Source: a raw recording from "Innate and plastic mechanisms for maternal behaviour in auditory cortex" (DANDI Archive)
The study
The authors image calcium in excitatory or inhibitory neurons of the auditory cortex of female mice while playing pure tones, recorded pup distress calls, or calls morphed to be faster or slower. They ask how much of the cortex's sensitivity to pup calls is innate, and how experience with pups and oxytocin shape it.

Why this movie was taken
It belongs to a series on an initially pup-naive virgin female, co-housed with a mother and litter, tested for retrieval every 12 h and imaged when naive, at first retrieval and 24 h later. This is the 24 h stage, with pure tones in half-octave steps; tone times are not stored. Two-photon imaging in vivo of a calcium indicator (not named) in excitatory neurons; a cell brightens as calcium rises with firing. One grey panel, about 0.26 s per frame, 59.14 s, cut from a longer recording (raw frames 926-1159 of 1450). Running mean of 3 frames (0.8 s), so fast events are blurred; light smoothing, fixed contrast, gamma 0.7. No motion or bleaching correction; scale not recorded; the picture may be rotated or mirrored. The excerpt was not chosen for its content and may be uneventful.

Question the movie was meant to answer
Which excitatory neurons, if any, change in brightness during the tone session, when and for how long? Without tone times, changes cannot be assigned to particular sounds.

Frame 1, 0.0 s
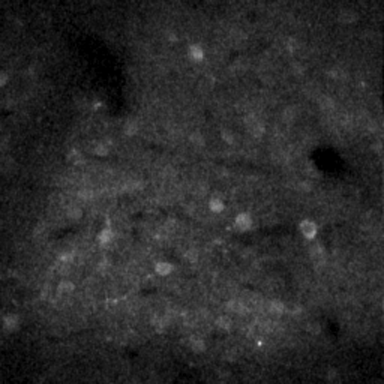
Excitatory neurons of the auditory cortex sit here in a mesh of dendrites and axons, the neuropil, which gives the diffuse glow between cell bodies. Blood vessels carry no indicator, so they probably account for the dark gaps, including the sharp oval one and the broad elongated one. When a pyramidal cell fires, voltage-gated channels admit calcium, the indicator brightens within a fraction of a second, and the signal fades over one to a few seconds as calcium is pumped out and the indicator releases it. In auditory cortex generally, a sound recruits small neuronal ensembles that differ from one presentation to the next (PMC12685297). The session probes which cells respond to half-octave tones a day after this female first retrieved pups, a baseline for asking how experience reshapes tuning.

At this moment about half a dozen somata stand out from many faint ones. One has a bright rim around a dimmer centre, as expected when the indicator is kept out of the nucleus; others look filled, perhaps because the optical plane misses the nucleus or indicator has entered it. Another soma gives off a short process, probably a proximal dendrite. A single frame cannot separate recent firing from high indicator expression, so none of these cells can yet be taken as resting.

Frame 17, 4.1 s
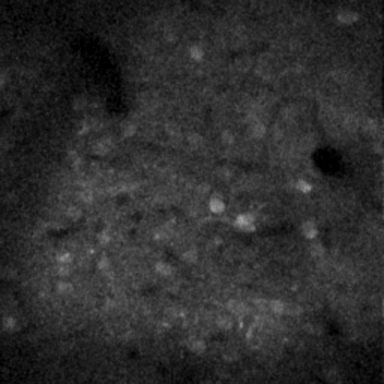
Different excitatory neurons take turns being active over these four seconds, rather than the population firing together. The ring-shaped neuron peaks near 0.8 s, then dims as its calcium is cleared. By 2.8 s a central soma brightens along with dendrites on both sides, peaks near 3.3 s and is still raised now. Action potentials spreading back into the dendrites, probably in a burst, would fill soma and branches together like this. A small soma beside the oval vessel lights up only at the end.

Deeper in the lower field, branched processes glow from about 2.0 to 3.3 s and then fade, with no clearly matching soma. They may belong to a neuron outside the optical plane, or carry a local dendritic spike. The vessels hold their position, which argues against a large focus shift.

The soma with the short process and another soma have dimmed since the first frame, so they had probably just fired.

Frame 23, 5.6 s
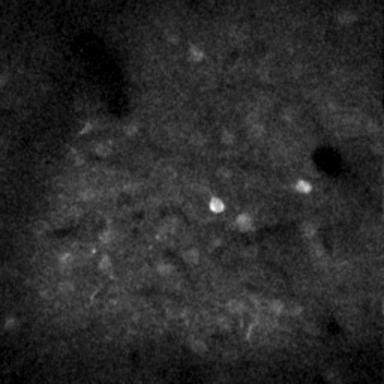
Different excitatory neurons become active in turn rather than the whole population rising together. The central soma that filled with its dendrites is now recovering: its branches fade into the neuropil by about 4.6 s, while the soma falls more slowly and is still slightly raised. Thin dendrites have more membrane per volume, so pumps probably clear their calcium faster, though their weaker signal also disappears into the background sooner.

The round soma next to it, already moderately bright, climbs from about 4.1 s, levels off, and jumps at 5.6 s, consistent with fresh spikes adding calcium before the earlier load has cleared. The small soma beside the oval vessel brightens until 4.6 s, sags slightly and rises again at 5.6 s, so it is probably firing repeatedly. Its neighbour further from the vessel dims. On the opposite side of the field, a short process beside the elongated vessel and two compact spots flare together near 4.6 s.

In the lower field, one short process stays bright while the surrounding field hardly changes, again suggesting a dendrite whose soma lies outside the plane. Whether tones drove any of this is unknown.

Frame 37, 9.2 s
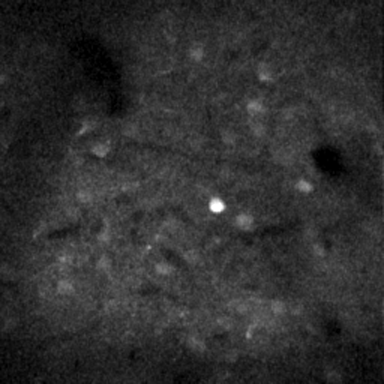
The round soma that jumped at 5.6 s now fires the strongest event so far. By 6.1 s it fills completely and a dendrite running away from it lights up, most likely because a burst of spikes spread back into the branch and opened calcium channels there. The dendrite is clear at 6.1 and 6.9 s, faint by 7.4 s and nearly lost in the neuropil by 7.9 s, while the soma remains bright to 9.2 s. The large soma probably clears its calcium more slowly, or keeps firing at a lower rate; its core reaches the display ceiling, hiding the peak and early decline.

The small soma beside the oval vessel dims until about 7.7 s, then rises slightly again, so its firing has slowed without stopping. A lower soma brightens around 6.9 s, then partly recovers. An upper soma with a short process appears by 7.9 s and persists. Two others brighten just before 9.2 s, one of them near the elongated vessel with a short process beside it; the tissue around them does not change, so both have probably just fired.

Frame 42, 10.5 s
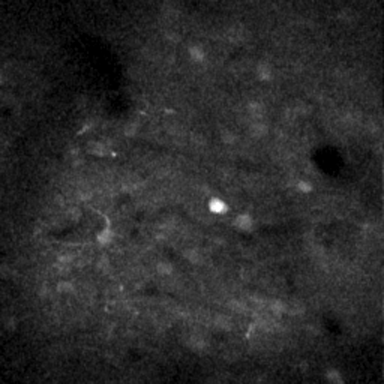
A neuron on the side away from the oval vessel starts to fire. It is the soma that gave off a short process in the first frame: from about 9.5 s it brightens, by roughly a third over the next second, and its curved dendrite fills with it, clear from 10.0 to 10.5 s. Spikes spreading back into the branch would raise soma and dendrite together in this way. A shift in depth could also bring such a cell into view, but nearby silent somata keep their contrast and the vessels their outlines while it appears, so firing is the better explanation. Only a slight sideways wobble of the brain shows, at the very end, after the rise. Bright specks and short processes near the elongated vessel appear over the same second, while two upper somata fade, probably as their calcium is cleared.

The round soma is still very bright more than four seconds after its burst. A single brief transient would normally have decayed further, which favours continued firing, though slow clearance or indicator saturation could add to it. Its outline widens on one side at 10.5 s, probably because of the wobble.

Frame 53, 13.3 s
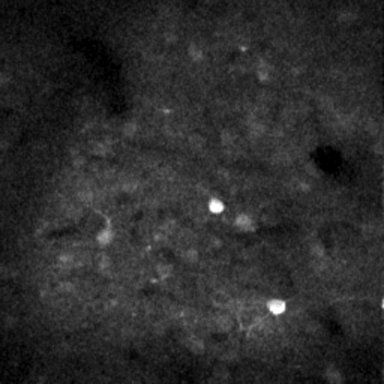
A second excitatory neuron, in the lower field, now fires strongly. Its soma is faint until 11.8 s, rises at 12.3 s and reaches the display ceiling by 13.3 s. This climb over about a second suggests a train of spikes adding calcium, though frame averaging stretches the onset. The neighbouring tissue and vessels stay put, so a focus shift is unlikely to explain it. A soma at the field edge brightens over the same second, with a thin process nearby. The two may share input, but one coincidence cannot show it.

The lower-field branches that glowed at 3 s light up again, and a process now appears to link some of them to this soma. The soma did not brighten at 3 s, however, so at least part of the branching probably belongs to another cell.

The neuron with the curved dendrite climbs further and peaks, soma and branches together, at 12.3 to 12.8 s, which supports sustained firing. A beaded process brightens from 11.5 s, peaks near 12.3 s and fades without a clear soma. The cell beside the oval vessel recovers, whereas the round soma's core stays at the ceiling seven seconds after its burst, probably with continued spiking.

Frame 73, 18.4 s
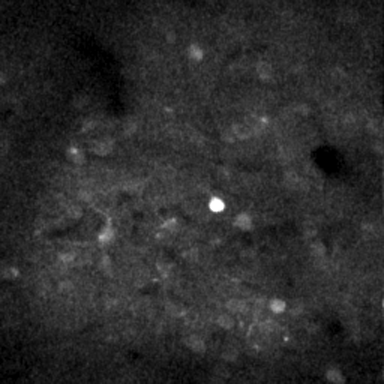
The lower-field neuron stops its strong firing and clears its calcium, while the round neuron fires a second strong burst. The lower soma stays near the display ceiling until 14.1 s, then dims steadily, losing half its signal in a little over two seconds, and is still above its surroundings at 18.4 s. This slow fall suggests a large calcium load, perhaps with some residual spikes. The round soma, which had begun to sink below the ceiling, fills again at 14.8 to 15.4 s, and its dendrite, faint at 14.1 s, is clear from 15.1 to 16.6 s. Fresh spikes rather than slow clearance therefore keep it saturated.

The lower-field branches brighten again at 16.6 s while the lower soma keeps fading, so most of them probably belong to another neuron, or carry a local dendritic event.

Elsewhere, the ring-shaped neuron from the first second fires again near 14.6 s, about doubling in brightness and then recovering. A short process peaks near 15.1 s and an elongated structure, perhaps a soma with its dendrite, near 16.6 s. An upper soma rises by 15.1 s and remains raised. Bright spots appearing in several places at 18.4 s may partly reflect slight brain motion.

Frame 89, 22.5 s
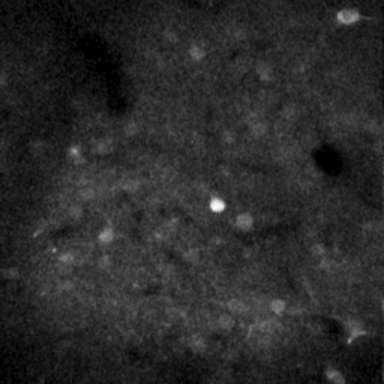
Activity is being handed over again: long-active excitatory neurons recover while another fires at the field's edge. The round soma, saturated since its second burst, shows grading inside its core at 22.5 s, so its calcium has probably fallen as spiking slows. The lower-field soma keeps clearing its own load.

The neuron with the curved dendrite stays bright until about 20.7 s, some ten seconds after it began to rise, which suggests prolonged firing. Its branch then sinks toward the neuropil while the soma fades more gradually, the order expected when spiking stops. Near the elongated vessel, a compact spot on a faint soma peaks around 19.2 s and declines over about three seconds.

The newly firing neuron, near the upper edge on the oval vessel's side, is faint at 21.2 s and jumps by 22.5 s, when a process shows and its nucleus stays dim, favouring a burst. Beside a small vessel in the lower field, a forked process, probably dendritic, brightens from 21.8 s. The main vessels stay nearly fixed, so motion contributes little.

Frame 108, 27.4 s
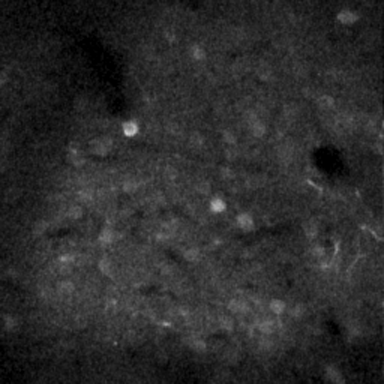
A scattered set of dendrites below the oval vessel becomes active together, while the earlier bursts subside. Several thin, branched segments appear between 25.9 and 26.6 s and strengthen by 27.4 s, with no matching bright soma. Their shared onset suggests branches of one neuron whose soma lies outside the plane, invaded by back-propagating spikes or by a dendritic calcium spike. Several neurons sharing input could look the same. The main vessels stay put, so a large focus shift is unlikely.

A soma at the tip of the elongated vessel, faint until 26.6 s, jumps by 27.4 s with a bright rim and dimmer nucleus, favouring a fresh burst. Its rise follows the dendrites' onset, but nothing visible links them.

The round soma dims steadily below the display ceiling, supporting slowed spiking and continued calcium clearance. The upper-edge neuron loses its process by about 25 s while its soma stays raised, and the forked process fades over a similar time. The ring-shaped neuron that fired at the start and near 14.6 s does so briefly again, peaking around 24.5 s and then dimming.

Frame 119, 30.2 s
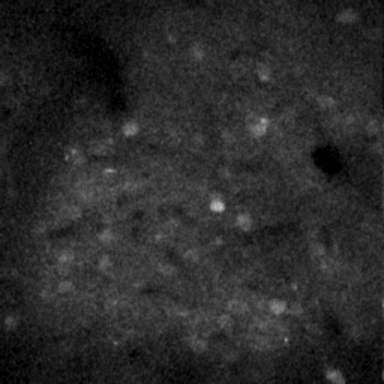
Three excitatory neurons between the oval vessel and the upper edge become active almost together, the clearest joint rise so far in a field where most events are staggered. All three are faint at 27.4 s. They rise by 28.4 s and are strongest around 28.7 to 29.2 s, when the uppermost shows a thin process, probably a dendrite carrying back-propagated spikes. They then decline, as expected after a short burst. Shared input, perhaps a tone, could recruit such a cluster, but a single coincidence without tone times cannot show it. The vessels hold position, so a large focus shift is unlikely. The brightest soma gains a compact spot on its edge at 30.2 s, possibly a separate process crossing it.

The dendrites below the oval vessel clear within about two seconds, the outer branches first. Their shared decay fits one brief event but does not prove a common parent cell. The soma at the elongated vessel's tip also dims, while the round soma stays raised. A soma at the lower edge brightens from 29.7 s.

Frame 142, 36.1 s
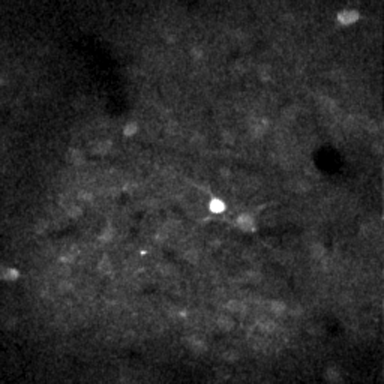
The round neuron fires a third strong burst, this time from a largely recovered state. Its soma dims until 34.1 s, starts to climb at 34.8 s and reaches the display ceiling by 35.3 s, with a faint process at first and several visible by 36.1 s. Spikes probably spread back into its dendrites and opened calcium channels there. The rise takes little more than half a second, as short as the frame averaging allows, so the spike train began abruptly. The neighbouring central soma follows about a second later, still modest at 36.1 s, with processes around it. It may be firing too, or the round neuron's dendrites may pass beside it; crossing branches cannot be assigned.

Elsewhere, activity stays staggered. A soma above the oval vessel peaks near 32.3 s, and the one at the elongated vessel's tip rises again at 33.3 s, then decays. A neuron at the opposite field edge appears by 32.3 s and stays raised. The upper-edge neuron that fired at 22.5 s fires again from about 35 s, to a similar peak. A compact spot without a soma persists from about 33.3 s, perhaps a dendrite or axonal bouton. The main vessels barely move, so a large focus shift is unlikely.

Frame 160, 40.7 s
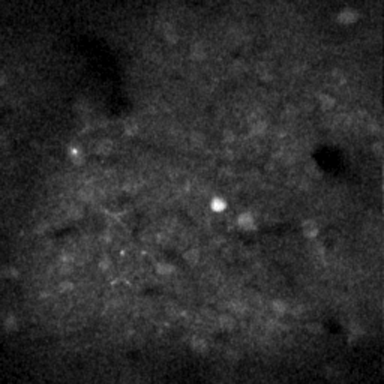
The round neuron and its neighbour recover from their shared active period, dendrites first. Processes around both are clearest at 36.9 s, when the central soma reaches nearly twice its resting brightness and branches extend from its far side. Its own firing is therefore likely, although crossing branches of the round neuron remain possible. The round soma's upper process is nearly lost by 38.4 s and its lower one by about 39.2 s, whereas its soma stays near the display ceiling and shows grading only by 40.7 s. This repeats the dendrite-before-soma clearance of its first burst.

The forked lower-field branches, which also glowed with the central soma near 3 s, light up with it again at 36.9 s and fade by 38.4 s; they may be its distant dendrites or share its input. A short process nearer the compact spot does the same. The field-edge and upper-edge neurons dim.

Below the oval vessel, the ring-shaped neuron fires again from 39.9 s. By 40.7 s fine branches appear, and the compact spot near the elongated vessel flares as it did near 19 s, so it is probably active again. The brain wobbles slightly sideways here, so motion may contribute to the fine branches.

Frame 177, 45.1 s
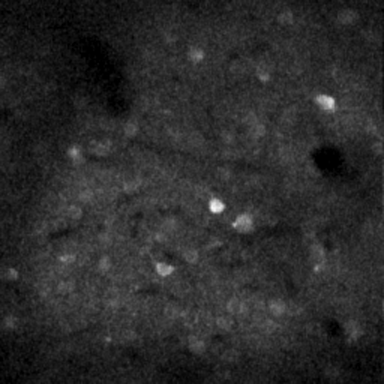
A new group of excitatory neurons is recruited toward the upper edge while earlier activity subsides. The soma above the oval vessel is faint until 42.2 s, starts to rise at 43.0 s, and is strongly bright from 44.3 to 45.1 s, so it probably fires a train of spikes. Two upper somata brighten more modestly from about 43.5 s. Shared input, perhaps a tone, could explain this second near-joint rise in the region. Separately, a lower-field soma jumps only at 45.1 s, consistent with a fresh burst.

A compact spot appears on the central soma's edge at 43.0 s, peaks near 43.5 s and dims. The soma itself also rises by about a quarter and peaks at the same time, so the cell probably fires weakly, and the spot may be the base of one of its dendrites or a crossing one. The ring-shaped neuron below the oval vessel recovers. The forked process beside the small vessel flares again near 43.8 s, and another spot, near the lower edge, flares at 42.2 s and decays over about two seconds.

The fine branches disappear by 42.2 s, and the bright spot near the elongated vessel fades more slowly. The round soma brightens again slightly around 41 to 42 s and near 45 s, so it is still spiking at a low rate rather than only clearing calcium.

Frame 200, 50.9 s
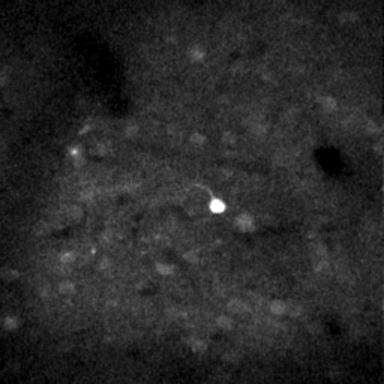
The round neuron fires a fourth strong burst, this time without its neighbour. Its soma recovers gradually until 49.9 s, then reaches the display ceiling within a second. Its dendrite lights up along much of its length by 50.9 s, as expected if a rapid train of spikes spreads back into the branch. The central soma stays flat, so the two cells can be active independently, and their joint rise near 36 s need not reflect a fixed coupling. The vessels hold position, so a focus shift is unlikely to explain the burst.

The soma above the oval vessel stays bright to about 46 s, then clears most of its calcium over some four seconds, suggesting its firing has stopped. The lower-field soma falls mostly within a second, consistent with a smaller load. A soma between the round neuron and the upper edge appears at 47.1 s and fades by 49.9 s, probably after a brief burst.

The neuron with the curved dendrite also fires briefly: its soma brightens by about half and its dendrite reappears near 46.2 s, both fading within two seconds. The compact spot near the elongated vessel flares at the same time. Below the oval vessel, short processes around a dark centre glow near 47.1 s and a spot beside them flares at 49.2 s.

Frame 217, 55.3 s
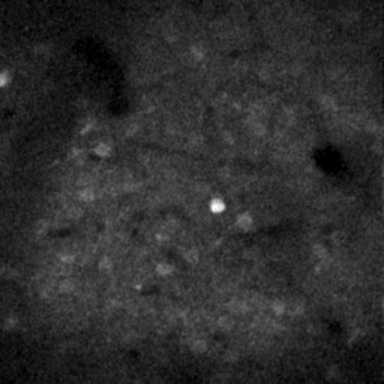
The round neuron recovers from its fourth burst while a different excitatory neuron fires at the field edge, beyond the elongated vessel. The round neuron's dendrite shortens from its far end after 50.9 s and is nearly lost by 53.8 s. The soma shows clear grading only at 55.3 s, so its calcium again outlasts the dendritic signal. The central neighbour stays nearly flat. The edge soma emerges at 52.5 s, is strong by 53.3 s and remains raised at 55.3 s, which suggests a spike train, although the field cuts the cell off.

The soma above the oval vessel brightens briefly around 52.5 to 53.3 s. Below that vessel, the short processes around a dark centre are clear again at 53.3 s, then fade; they may be a neuron with a dim nucleus or dendrites around a small vessel.

The compact spot near the elongated vessel decays over about four seconds. At 55.3 s a nearby soma and a short process beside it brighten together, as they did near 9.5 s. The vessels and silent somata around them keep their appearance, so renewed firing is more likely than motion through focus.

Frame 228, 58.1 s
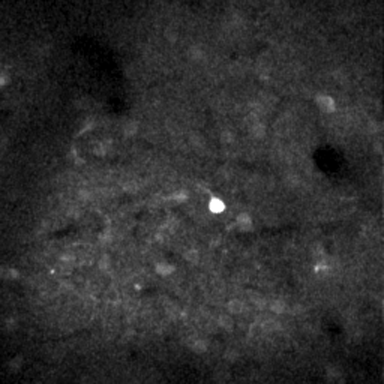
The round neuron fires a fifth strong burst before its calcium from the fourth has cleared. Its soma, graded at 55.3 s, reaches the display ceiling by 56.3 s as its dendrite reappears. The branch stays clear to 57.6 s and weakens slightly by 58.1 s, consistent with a short spike train spreading back into it. Only about five seconds separate these bursts, so this cell is by far the most active here. Its central neighbour again stays nearly flat.

On the round neuron's other side, a faint soma brightens with a forked process from 57.1 s, peaks at 57.6 s and is already fading at 58.1 s. It probably fired a smaller burst, although an overlying dendrite is possible. The soma above the oval vessel rises from about 57 s, while the edge soma dims.

A compact lower-field spot flares at 55.8 s and decays over roughly 1.5 seconds without a visible soma, perhaps a bouton or dendritic event. Another, below the oval vessel, which also flared at 49 s, strengthens from 56.8 s. At 58.1 s the neuron with the curved dendrite starts to brighten together with fine processes around it, while the oval vessel keeps its outline.

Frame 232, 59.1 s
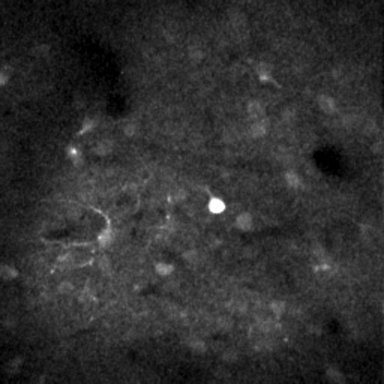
The neuron with the curved dendrite fires its strongest event of the recording in the final second. From 58.1 to 59.1 s its soma more than doubles in brightness while the curved dendrite, a second process meeting the soma and finer branches fill with it, as expected when a burst of spikes spreads back through the dendritic tree. The same branches showed near 12 s, when the cell was also bright. The vessel beside it and the silent somata around it stay nearly unchanged, so a shift in focus is unlikely to be the main cause, though a small contribution cannot be excluded.

Other structures join in: beaded segments appear nearby, the compact spot near the elongated vessel flares again, an upper soma regains its process, and a soma close to the oval vessel brightens. So many simultaneous rises could reflect shared input, an arousal change or some motion. Two lower-field spots and the forked process beside the round neuron fade as their own events end.

The round soma stays saturated with its dendrite still visible, probably from continued spiking. Over the minute, it alone fills to the display ceiling again and again; most other cells brighten more modestly at scattered times, several of them repeatedly, and none can be tied to a tone.

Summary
Excitatory neurons in this mother-co-housed female's auditory cortex fire sparsely and mostly at staggered times. Spikes admit calcium through voltage-gated channels; pumps and buffers then lower it, so the indicator reports recent firing. One round neuron dominates. It bursts strongly near 6, 15, 35, 51 and 56 s, and is still saturated at 59.1 s. Its dendrites often brighten with the soma, as expected from back-propagating spikes, and fade first.

Other cells are active more modestly, several of them repeatedly: a ring-shaped neuron near 1, 15, 24.5 and 40 s, an upper-edge neuron near 23 and 36 s, and the soma at the elongated vessel's tip near 27.5 and 33 s. A lower-field neuron fires strongly once, near 13 s. The neuron with the curved dendrite is raised from about 10 to 21 s, briefly near 46 s, and strongly in the last second. Three neurons near the upper edge rise almost together around 29 s. Dendrites below the oval vessel light up near 27 s without a visible soma. The brain wobbles only slightly, so most of these changes probably report firing.

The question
The movie answers partly. It shows which neurons brighten, and roughly when and for how long. The round neuron is only moderately bright at 0.0 s, at the display ceiling in its core at 10.5 s, reduced at 27.4 s and saturated again at 59.1 s; its elevations outlast each burst by many seconds. The vessel-tip soma is clear at 27.4 s, and the cell above the oval vessel at 45.1 s; most such events last one to several seconds, falling to half in about one to three. Saturation hides peak sizes and averaging blurs onsets. Without tone times, no response can be called sound-driven, and one excerpt cannot show an effect of experience.

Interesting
1. The round neuron bursts repeatedly while its central neighbour is often flat. It may be intrinsically bursty, strongly driven, or unhealthy from indicator overexpression, since its centre is never darker than its rim, even when dim. Two other tone recordings of this mouse and one of another mouse also contain at least one soma that is raised for much of the time, so such a cell is not peculiar to this excerpt. Elsewhere, a sparse set of auditory cortex cells bursts reliably to a trained sound (PMC7459331), but nothing here shows what drives this one. Compare silent and tone periods across sessions, with targeted patch recording and a nuclear marker.

2. Dendrites below the oval vessel become active together near 27 s, clear within about two seconds, and this pattern does not recur. Lower-field branches, by contrast, light up near 3, 13, 16.5 and 37 s, at 3 and 37 s together with the central soma. Either set could carry a local dendritic spike or belong to a neuron outside the plane; the second could be the central cell's own. I am confident the events are real, but not of their parent cells. Fast volumetric imaging of sparsely labelled cells would test this.

3. The neuron with the curved dendrite fills overlapping branches near 12, 46 and 59 s while vessels and silent somata nearby stay almost unchanged. Firing is therefore the likely cause, but several other structures brighten with it at the end, so arousal, shared input or slight motion may add to it. Image with a static second marker while tracking running and pupil size.

